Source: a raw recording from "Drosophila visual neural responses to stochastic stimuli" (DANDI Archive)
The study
The authors image motion-detection neurons in the optic lobe of living flies by two-photon microscopy during visual stimulation. They alter ion channel expression in single cell types to ask how input timing sets the speed tuning of the direction-selective T4 (light edges) and T5 (dark edges) cells.

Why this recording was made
It is one of many, not chosen for what it shows, and may be uneventful. By its label (T4T5_GC6f_Mi1) it is a genetic control: a female with the Mi1 driver but no manipulation. T4 and T5 express GCaMP6f, brighter when calcium rises. Left: fluorescence, fixed contrast. Right: dF/F against each pixel's 25th percentile in this clip, from -51.9% (black) to +446.3% (white), dim pixels damped. The clip covers 0 to 59.69 s: 195 frames, each averaging 4 raw frames, about 0.31 s apart, assuming 13 Hz (a series header says 3 Hz, taken to be an error). It is raw frames 1-780 of 11199. Averaging and 1 px smoothing limit fast detail. Stored frames appear already motion-corrected, so black margins and jumps can occur; horizontal stripes or uniform flicker are probably stray stimulus light. No bleaching correction. Stimulus identity and times, scale and orientation are not recorded.
Question for this clip: does fluorescence in the imaged field change over the minute, and if so where and when, and could any change come from movement or stray light?

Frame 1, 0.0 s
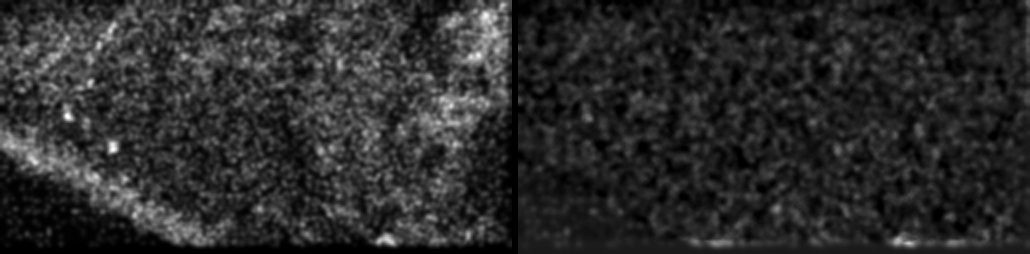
T4 and T5 cells are the fly's first strongly direction-selective neurons. From other work, T4 dendrites in medulla layer 10 combine spatially offset, differently timed inputs, including Mi1, to detect moving light edges; T5 dendrites in lobula layer 1 do the same for dark edges through other inputs. Both send axons to the lobula plate, where four layers each receive cells tuned to one cardinal direction (PMC7069908). Motion in the preferred direction depolarises a cell and opens calcium channels, and GCaMP6f reports the calcium rise, with a decay of hundreds of milliseconds. The study asks whether ion channels that set input timing also set speed tuning; in this control, Mi1 should be unmanipulated.

At this moment the population shows no clear calcium response. Weak GCaMP6f fluorescence fills a broad territory, probably densely packed T4/T5 neurites, with stronger signal in a patch on one flank and in an oblique band bordering a dark, probably unlabelled region. In two other control flies of this dataset the matching band brightens about threefold when stray stimulus light rises and not when it falls, so it is probably labelled T4 tissue, perhaps the dendrites in medulla layer 10, rather than sheath. dF/F is only fine, scattered speckle, consistent with photon noise, with no column or layer rising together. The brighter dF/F strip at the field's edge is more likely a motion-correction margin than activity.

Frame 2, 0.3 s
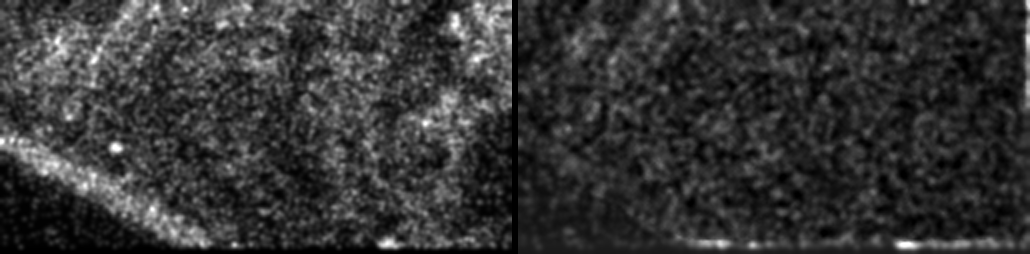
The slanting fibres near the oblique band, probably T4/T5 neurites, become brighter by a third to a half, more than anything else in the field, but one frame cannot yet establish a calcium response. dF/F lifts along a few slanting streaks, matching a thin, beaded process that now stands out better, probably a neurite or bundle. The oblique band gains only about a tenth, and much of the remaining territory brightens slightly too, so part of the change may simply be a dim first frame. The bright patch on the opposite flank barely changes.

A preferred-direction stimulus could raise calcium in just some of these cells within 0.3 s. Tissue movement remains possible: a second spot dims and the dF/F margin strips strengthen. However, the beaded process and the compact bright spot nearby keep their places, and the unlabelled region does not clearly brighten, so neither sideways movement nor stray light explains the fibres well. A calcium response should persist in these fibres over later frames.

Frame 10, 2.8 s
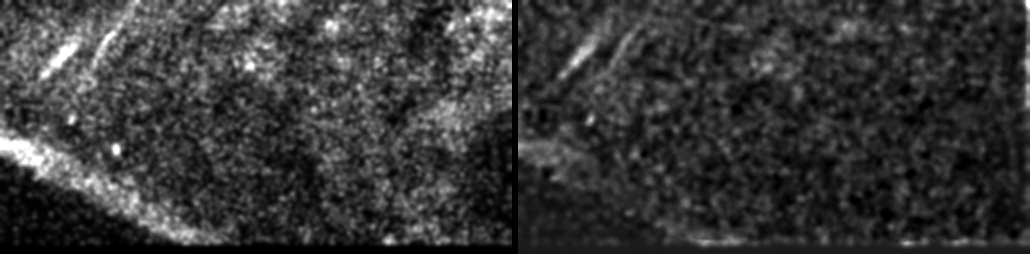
Calcium probably rises in the slanting fibres and the oblique band, a set of connected-looking T4/T5 structures, while the rest of the field changes little. The fibres climb from the first frames to about twice their resting signal and stay there through 2.8 s. The band gains about half by 0.6 s, then abruptly reaches more than double by 2.8 s. In two other control flies the same band brightens strongly when stray stimulus light rises, and in one of them similar slanting fibres do too, so a driven group of T4 dendrites and their axons is a plausible reading. A small cluster deeper in the territory also brightens by 2.5 s and is more diffuse at 2.8 s.

Sideways movement is too small to double a broad band. A depth shift could bring fibres into focus and cannot be excluded, since the compact spot dims at 2.5 s and then returns; but that spot is bright in the frames just before and after and does not follow the band's rise. Stray light does not account for it, because the unlabelled region stays dim and the change follows particular structures. What drove the cells is unknown.

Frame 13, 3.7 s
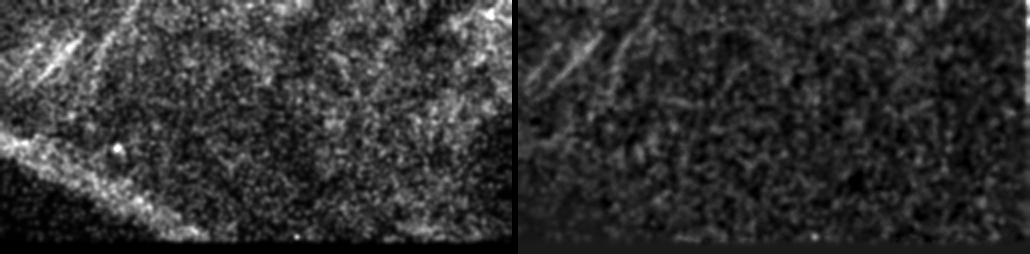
The oblique band loses its extra signal over about 0.6 s while the slanting fibres stay active and change pattern. The band holds near its peak at 3.1 s, dims at 3.4 s and is almost back to its starting level by 3.7 s, a pace GCaMP6f allows once calcium entry stops. The fibres together keep nearly all their signal: the process near the field edge lengthens at 3.1 s while still bright, becomes thin and beaded at 3.4 s, and by 3.7 s has a fainter parallel process on its outer side. Calcium may be falling in the probable T4 dendrites of the band while neighbouring axons remain raised.

Tissue crossing the focal plane is the main alternative, because the empty lower margin begins to widen and its dF/F strip weakens by 3.7 s, and the smaller spot fades by 3.1 s. The compact spot stays bright and almost in place, so any shift is small. The unlabelled region does not change, which rules out stray light as the cause. The rest of the T4/T5 territory stays near rest.

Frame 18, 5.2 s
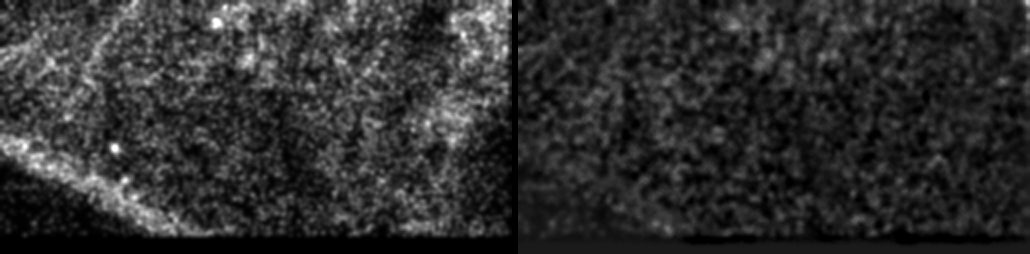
The slanting fibres, probably T4/T5 neurites, lose their raised signal unevenly, from about twice rest to little above it by 5.2 s. At 4.0 s the outer parallel fibre brightens while the main process breaks up. By 4.6 s the main process and its inner neighbour are both continuous and sharp, and they stay so at 4.9 s. By 5.2 s the main process is almost gone and its neighbour is faint. The oblique band, back near rest at 3.7 s, rises once more at 4.0 s and then stays only a little raised. Fading calcium, with different fibres driven at different moments, would fit this.

Movement also contributes. The empty margin along the lower edge widens steadily to 4.6 s, implying that the brain shifted and was realigned, so some fibres may have changed focus. The compact spot holds its place. At 5.2 s a separate cluster of neurites brightens far from the band, at the edge of the field opposite the lower margin, by roughly half; one frame cannot separate calcium from focus there. Stray light stays flat. Most of the T4/T5 population shows no coordinated rise.

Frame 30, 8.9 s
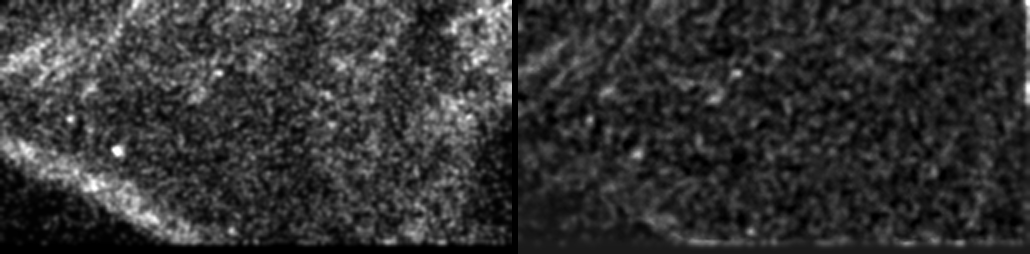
The slanting fibres, probably T4/T5 neurites, settle close to their resting signal and then begin to rise again by 8.9 s. The cluster that lit up at 5.2 s fades by 5.8 s, over about 0.6 s, as a brief calcium rise would. A fibre segment reappears at 5.8 s, another is bright at 6.8 s, and an outer fibre is sharp at 7.7 and 8.3 s. By 8.9 s several parallel streaks lie beside it, the oblique band gains about a fifth, and a pair of puncta brightens deeper in the territory. Several labelled structures rising together make a new calcium response possible.

Movement confounds single appearances. The compact spot is nearly lost at 5.8 s and restored by 6.5 s, and a smaller spot is clear at 7.7 s, weak at 8.3 s and back at 8.9 s, as small varicosities leaving and entering focus would be. Slow sideways drift adds dF/F at displaced edges of the spot, the band's lower end and the lower margin. Stray light is flat for most of this time and only starts to rise at the end; it would not select these structures.

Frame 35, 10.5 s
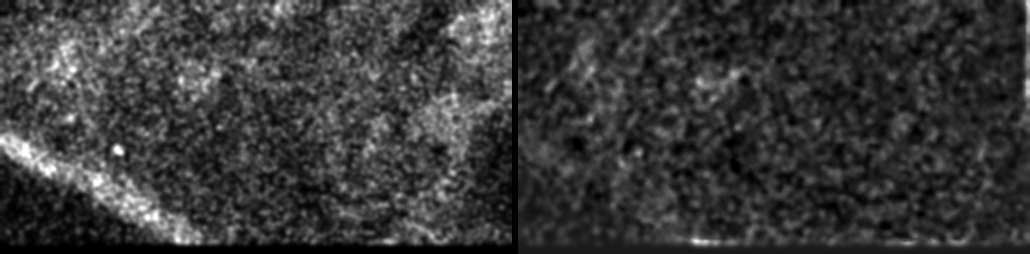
A patch of T4/T5 neurites deep in the territory reaches about twice its resting signal at 9.2 s and stays well raised through 10.5 s, a probable calcium response. The paired puncta from 8.9 s merge into this patch, and it holds its place for over a second, longer than GCaMP6f would carry a single brief pulse, so calcium probably keeps entering. The oblique band climbs at the same time, to about 70% above rest by 10.5 s, and the slanting fibres rise by about half. Synchronous gains in three labelled regions favour driven cells over chance focus changes.

A visual drive is plausible because stray light starts to climb now, even in the unlabelled region, as if a light stimulus were spreading; T4 cells, which prefer light edges, would be the natural responders. That link is inferred, since the stimulus is not recorded. The light itself is uniform and cannot produce a patch or fibres. Movement still reshapes detail: fibre segments sharpen and blur from frame to frame and the compact spot dims at 9.2 and 10.2 s before recovering. Most of the field shows no coordinated rise.

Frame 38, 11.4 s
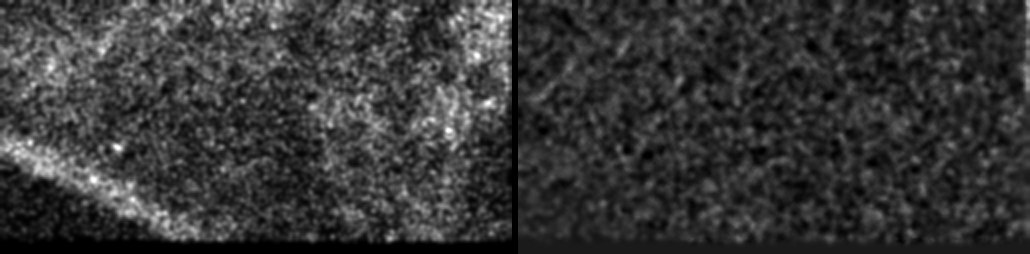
The deep patch of T4/T5 neurites loses its raised signal over about a second, as GCaMP6f would once calcium entry stops. The patch falls by nearly half at 10.8 s, further at 11.1 s, and reaches rest by 11.4 s, so its end is gradual rather than abrupt. The oblique band lags it, staying clearly raised through 11.1 s and dimming at 11.4 s, while the slanting fibres decline with the band. One fibre, probably a T4/T5 neurite, is sharp and beaded at 10.8 s and diffuse by 11.1 s. Different timing in patch and band would fit cells or compartments driven in sequence, though this is a guess.

Movement is superimposed: the smaller spot vanishes at 11.1 s and the dF/F strip along the lower margin goes by 11.4 s as the empty margin widens, implying another small shift of the brain. The compact spot stays almost in place. The neurites beside the flank patch look slightly brighter by 11.4 s, not yet convincingly. Stray light keeps rising slowly and evenly, so it cannot explain structures that dim.

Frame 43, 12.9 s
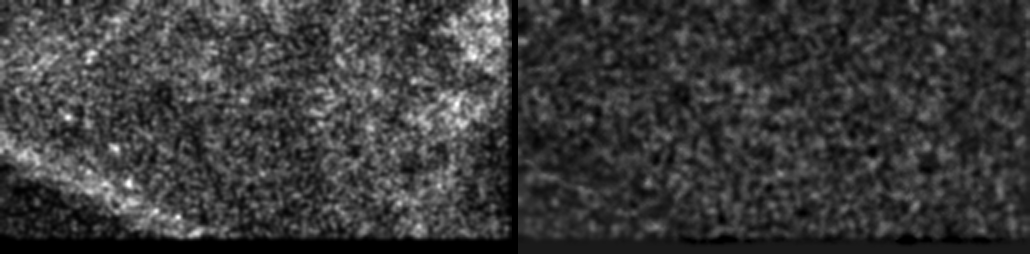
T4/T5 neurites at two sites show weak, local calcium rises while stray light climbs faster. The group beside the flank patch is about 50% above rest from 12.0 to 12.6 s and falls by 12.9 s; the deep patch, quiet at 11.7 s, regains about 40% at 12.6–12.9 s. Each rise lasts several frames at a fixed site, so photon noise alone is a poor explanation, though both are small. In two other control flies, T4/T5 neurites and the band respond strongly at about 12.3 s during the same light increase, so a light-edge response, probably T4, is plausible here in a much weaker form.

The dark unlabelled region brightens as much as the tissue does, so the broad lift in the fluorescence image is additive stray light, not a population calcium rise. The oblique band returns to rest. The brain probably still shifts slightly: the empty lower margin widens again from about 11.4 s, a slanting fibre is traceable at 12.0 s but not at 12.3 s, and the compact spot dims at 12.9 s. A thin dF/F line along the band at 12.9 s fits a displaced edge.

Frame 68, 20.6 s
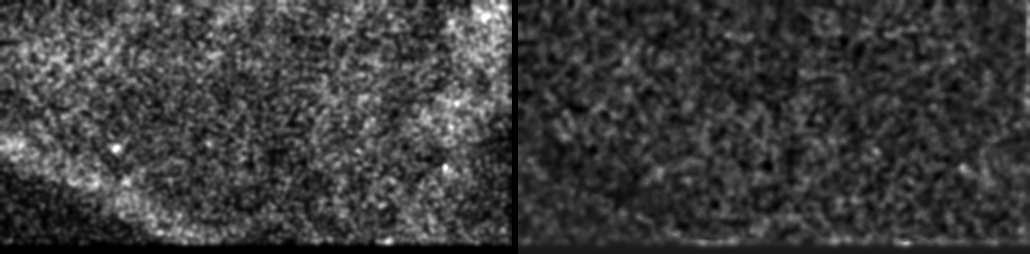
The T4/T5 population stays near rest, and the field's main change is stray light, which finishes rising and then holds. Brightness in the unlabelled region reaches about three times its early level by 14.5 s and stays near that until a slight fall at 20–20.6 s. Labelled and unlabelled areas gain a similar absolute amount, so this is added background and not calcium; its steadiness suggests a lasting bright display, with no moving edge reaching these cells' receptive fields. Without motion T4 and T5 would be expected to stay quiet, as they do: no layer, patch or column rises together.

The slanting fibres that flickered earlier are no longer distinct. Two puncta, one beside the flank patch at 19.4 s and another below it at 20.6 s, are each clear in a single frame, too little to establish calcium entry into a varicosity. The brain shifts again: the empty lower margin narrows at about 17 s and its dF/F strip returns, and by 20.6 s more of the oblique band's lower end is in view. The compact spot keeps its place, so alignment is holding.

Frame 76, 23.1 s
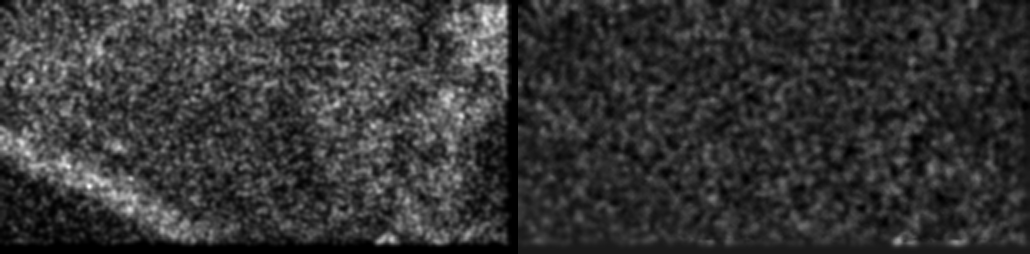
The T4/T5 population remains near resting calcium while stray light begins to fall. The unlabelled region loses about a quarter of its added brightness between 20.6 and 23.1 s and the tissue dims by a similar absolute amount, so this fade is background light decreasing and not calcium leaving the cells. It suggests that the display is slowly darkening, perhaps as a dark edge advances, a stimulus T5 cells would detect if it crossed their receptive fields. So far no neurites respond. The punctum below the flank patch is gone by 20.9 s, and the flank patch shows no dF/F rise.

Small movements explain the local changes. The bright structure at the lower margin comes further into view from 21.2 to 22.5 s as the empty margin narrows. The compact spot stays bright and in place through 22.8 s, then almost disappears at 23.1 s without a consistent change in the neighbouring oblique band, so a brief loss of focus is likely but not proven. The dF/F strip at the flank-side edge is gone by 22.8 s and an empty margin opens there, a sign of sideways correction.

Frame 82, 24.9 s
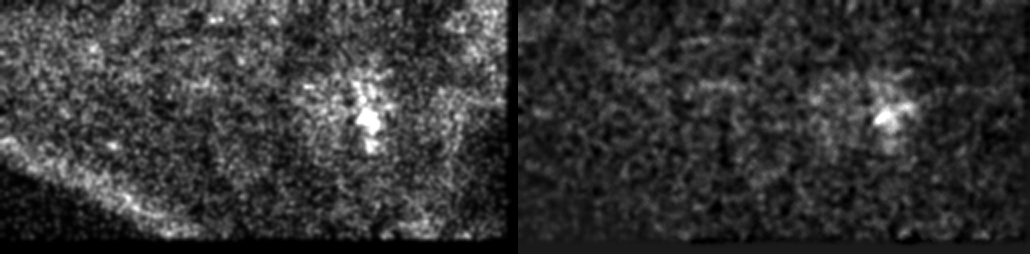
T4/T5 neurites respond in a wave that crosses the territory as stray light falls, the strongest calcium event so far. At 23.7–24.0 s weak activity appears at two places nearer the lower margin: a spot on the flank side and a streak closer to the oblique band. On the flank side the active site moves away from the margin, crossing about a third of the field's height in 0.9 s; it is a faint patch at 24.3 s, a cluster beside the flank patch at 24.6 s, and an intense core at 24.9 s, nearly four times rest, with a weaker halo. The other front advances in parallel and reaches the deep patch by 24.9 s.

An edge crossing neighbouring receptive fields would recruit retinotopically ordered cells like this, and two lobula plate layers mapping the same visual space could give two fronts, though the layers are not identified here. Falling light points to a dark edge and so to T5; another control fly responds at about 24 s during the same fall. Uniform stray light cannot make moving sites. The compact spot and flank patch do not travel with them, so movement explains little.

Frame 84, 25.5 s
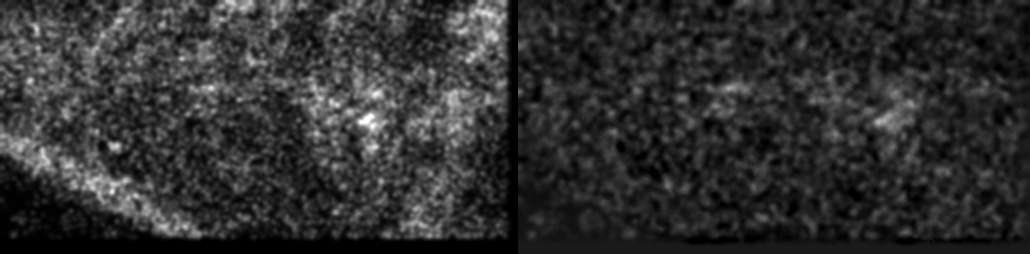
The driven T4/T5 neurites beside the flank patch begin to lose their calcium signal while the second front reaches its furthest point. The core declines in place, by about a fifth of its rise at 25.2 s and about two fifths at 25.5 s, so more than half of the response remains, concentrated in an oblique remnant in dF/F. The halo falls more slowly at first and still keeps about half of its rise. Clearance of calcium after a brief entry, slowed by GCaMP6f, fits this.

The deep patch, on the side nearer the oblique band, stays raised by about half through 25.5 s, and neurites at the edge of the field opposite the lower margin brighten at 25.2 s. The core no longer advances, but that second group continues outward, so activity still looks sequential, as expected if an edge is passing over a retinotopic array. Stray light approaches its floor at the same time, consistent with the dark edge having nearly crossed the display, although the stimulus itself is unrecorded. The compact spot and margins hold their places, making sideways movement a poor explanation; a small depth shift could add to the fade.

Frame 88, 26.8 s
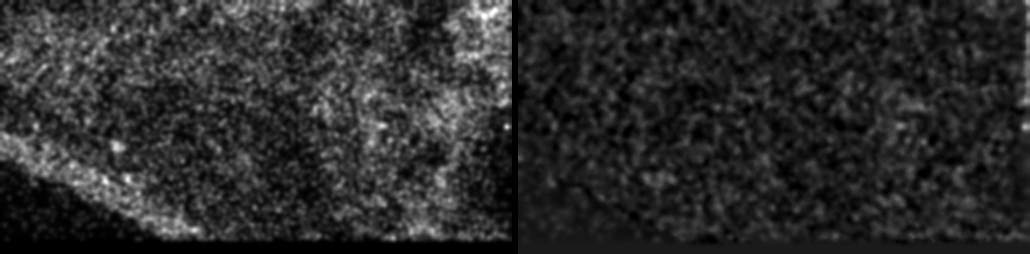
The T4/T5 neurites beside the flank patch let their calcium fall towards rest, with a tail that GCaMP6f would be expected to show. The core shrinks in place to a smaller bright site with a punctum just below it at 25.8 s, then to a weak point at 26.2 s. About a third of its peak rise is left at 25.8 s and a fifth at 26.8 s, when only faint neurites remain in the image. The main rise took about 0.6 s and the fall to half about 0.7 s, but the remainder is lost more slowly. A fast rise with a long tail fits calcium entry that stops before the cells finish clearing the ion.

The deep patch returns to rest by about 26 s, shortly after light in the unlabelled region has almost reached its floor, so the response ends as the display presumably finishes darkening. The compact spot stays visible in place, and the flank-side margin narrows only at 26.5 s, once the core has mostly faded, its dF/F strip returning at 26.8 s. Movement therefore explains little of the decline. No other T4/T5 group shows a sustained rise.

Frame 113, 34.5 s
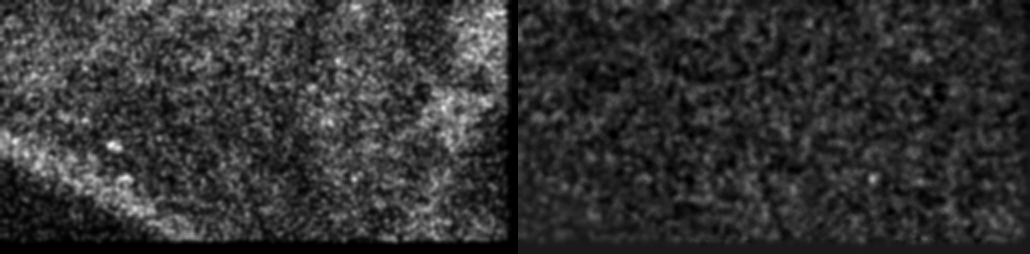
The T4/T5 group beside the flank patch finishes clearing its calcium after one small rebound, and the population then rests. Its signal rises again at 27.4 s to about twice rest, a fifth as large as the excess at the main peak in absolute terms after allowing for the tail, and fades to rest by 28.6 s. A brief second calcium entry in a few cells is possible, but it is weak and could include a change of focus. No other patch or layer responds.

Stray light stays at its floor until about 32 s and then climbs, so that by 34.5 s the unlabelled region is almost twice as bright. Nothing in the labelled tissue rises beyond this background. In two other control flies T4/T5 neurites and the band respond strongly near 34 s during the same increase; here the light returns without a detectable response. The brain meanwhile shifts slightly: the flank-side dF/F strip disappears at 28.0 s, returns at 29.2 and 30.8 s, then is lost as an empty margin opens. A slanting fibre is faintly traceable at 32.0 s. A lone punctum toward the flank at 34.5 s could be a varicosity or noise.

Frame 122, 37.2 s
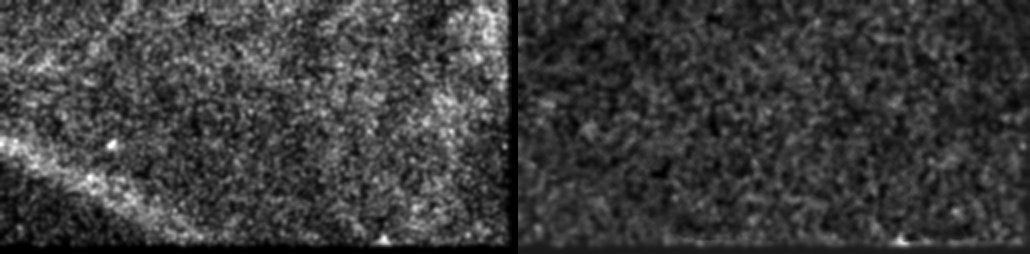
The T4/T5 population remains near resting calcium although stray light rises almost to its full level. Brightness in the unlabelled region grows by about half over these 2.7 s and the tissue gains a similar absolute amount, so the broad brightening is background light. If a light edge is sweeping the display, it evokes no detectable response now: the oblique band, the slanting fibres, the deep patch and the group beside the flank patch all stay near rest. These cells may be less responsive, or the responsive neurites may have left the focal plane.

The one clear local change is probably a bright structure carried into view by brain movement. By 35.1 s it shows at the lower margin, just as a dF/F strip returns along the same edge. It dims at 35.7 s, recovers and is still there at 37.2 s, never spreading into neighbouring neurites. Calcium entry there is possible, but a structure cut by a shifting edge would give high dF/F without any. The punctum from 34.5 s is gone by 35.1 s. At 37.2 s slanting fibres become faintly traceable, and the compact spot is still in place.

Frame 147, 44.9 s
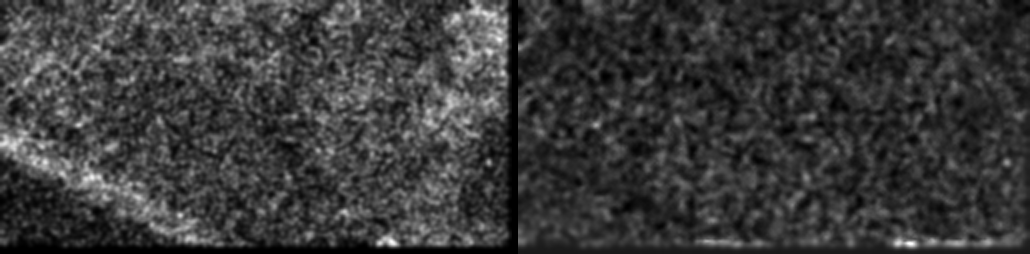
The T4/T5 population stays near resting calcium under nearly constant stray light, and the edge signal looks like displaced tissue. Background brightness in the unlabelled region holds at a plateau from about 38 to 43 s and begins to fall by 44.9 s. A steady bright display would give motion detectors little to respond to, which fits the quiet here, though the stimulus is not recorded.

From 38.5 s, dF/F rises along the lower margin both at the bright structure and, separately, where the oblique band's lower end meets the edge, strongest around 38.5–41.2 s and still present but weaker at 44.9 s. The empty margin closes over the same time and reopens from about 43 s, so two unrelated sites brighten together because a small brain shift exposes them; calcium entry would have no reason to follow the margin. A punctum near the flank patch at 41.2 s lasts one frame, too brief to support calcium entry. The compact spot is bright until 41.2 s, then weakens and is almost lost by 44.9 s with little sideways travel, while the band persists; residual depth drift is likely.

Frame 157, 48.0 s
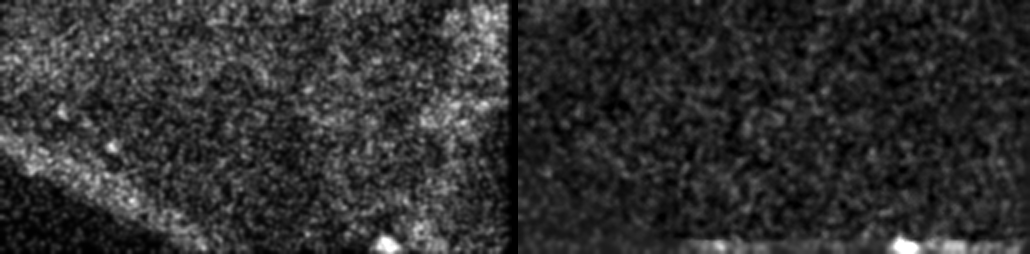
The T4/T5 population stays near resting calcium as stray light falls again, and the strong edge signal is best explained by the brain shifting. The unlabelled region loses more than half of its added brightness between 44.9 and 48.0 s, much as it did when a wave crossed these neurites near 24 s, but the group beside the flank patch and the deep patch do not rise beyond noise. Another control fly responds strongly at 46–47 s during the same fall. The drive may miss these cells this time, or the responsive neurites may have drifted out of focus.

Between 46.5 and 47.1 s the empty lower margin closes, and the bright structure there is exposed as a larger, rounded body through 48.0 s. dF/F thickens along the same margin at the oblique band's lower end and beside the structure. Pixels that were usually empty have a low baseline and give high dF/F without calcium entry, although a calcium rise within the structure cannot be excluded. The compact spot returns by 46.5–47.7 s in nearly its old place, as a varicosity re-entering focus would. A mid-territory punctum at 45.5 s is gone by 45.8 s.

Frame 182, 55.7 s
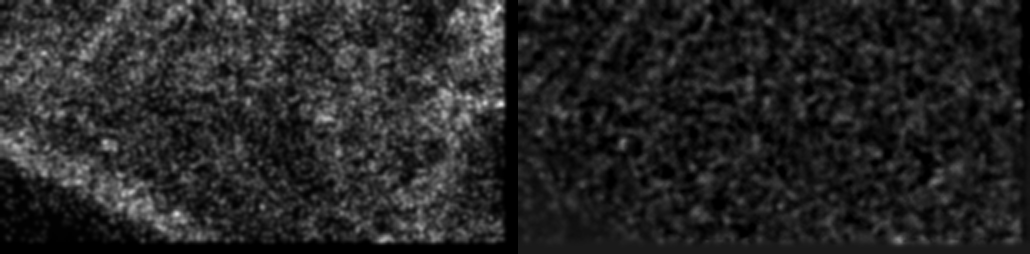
The T4/T5 population stays near resting calcium, and the bright structure at the lower margin leaves view in a way that supports brain movement over a response. Stray light reaches its floor by about 49.5 s and stays there, so the rest of the field is steady and dim. The structure remains a rounded body until about 52.0 s; then the empty margin opens and cuts it to a thin sliver by 53.2 s, and after a brief bright cap at 54.5 s almost nothing is left by 55.7 s. The dF/F at the oblique band's lower end fades over the same period. Calcium clearance within a neurite should dim it in place, not trim it from one side while an unrelated structure fades too.

The flank-side margin widens as well, so the correction is sideways as much as vertical. The compact spot is bright through 51.7 s, weak at 53.2 s, and broader at 55.7 s with a slight dF/F rise; a varicosity shifting through focus, or two lying close together, would explain this without calcium entry. A slanting fibre, probably a T4/T5 neurite, is faintly traceable again by 54.5 s. The group beside the flank patch stays quiet.

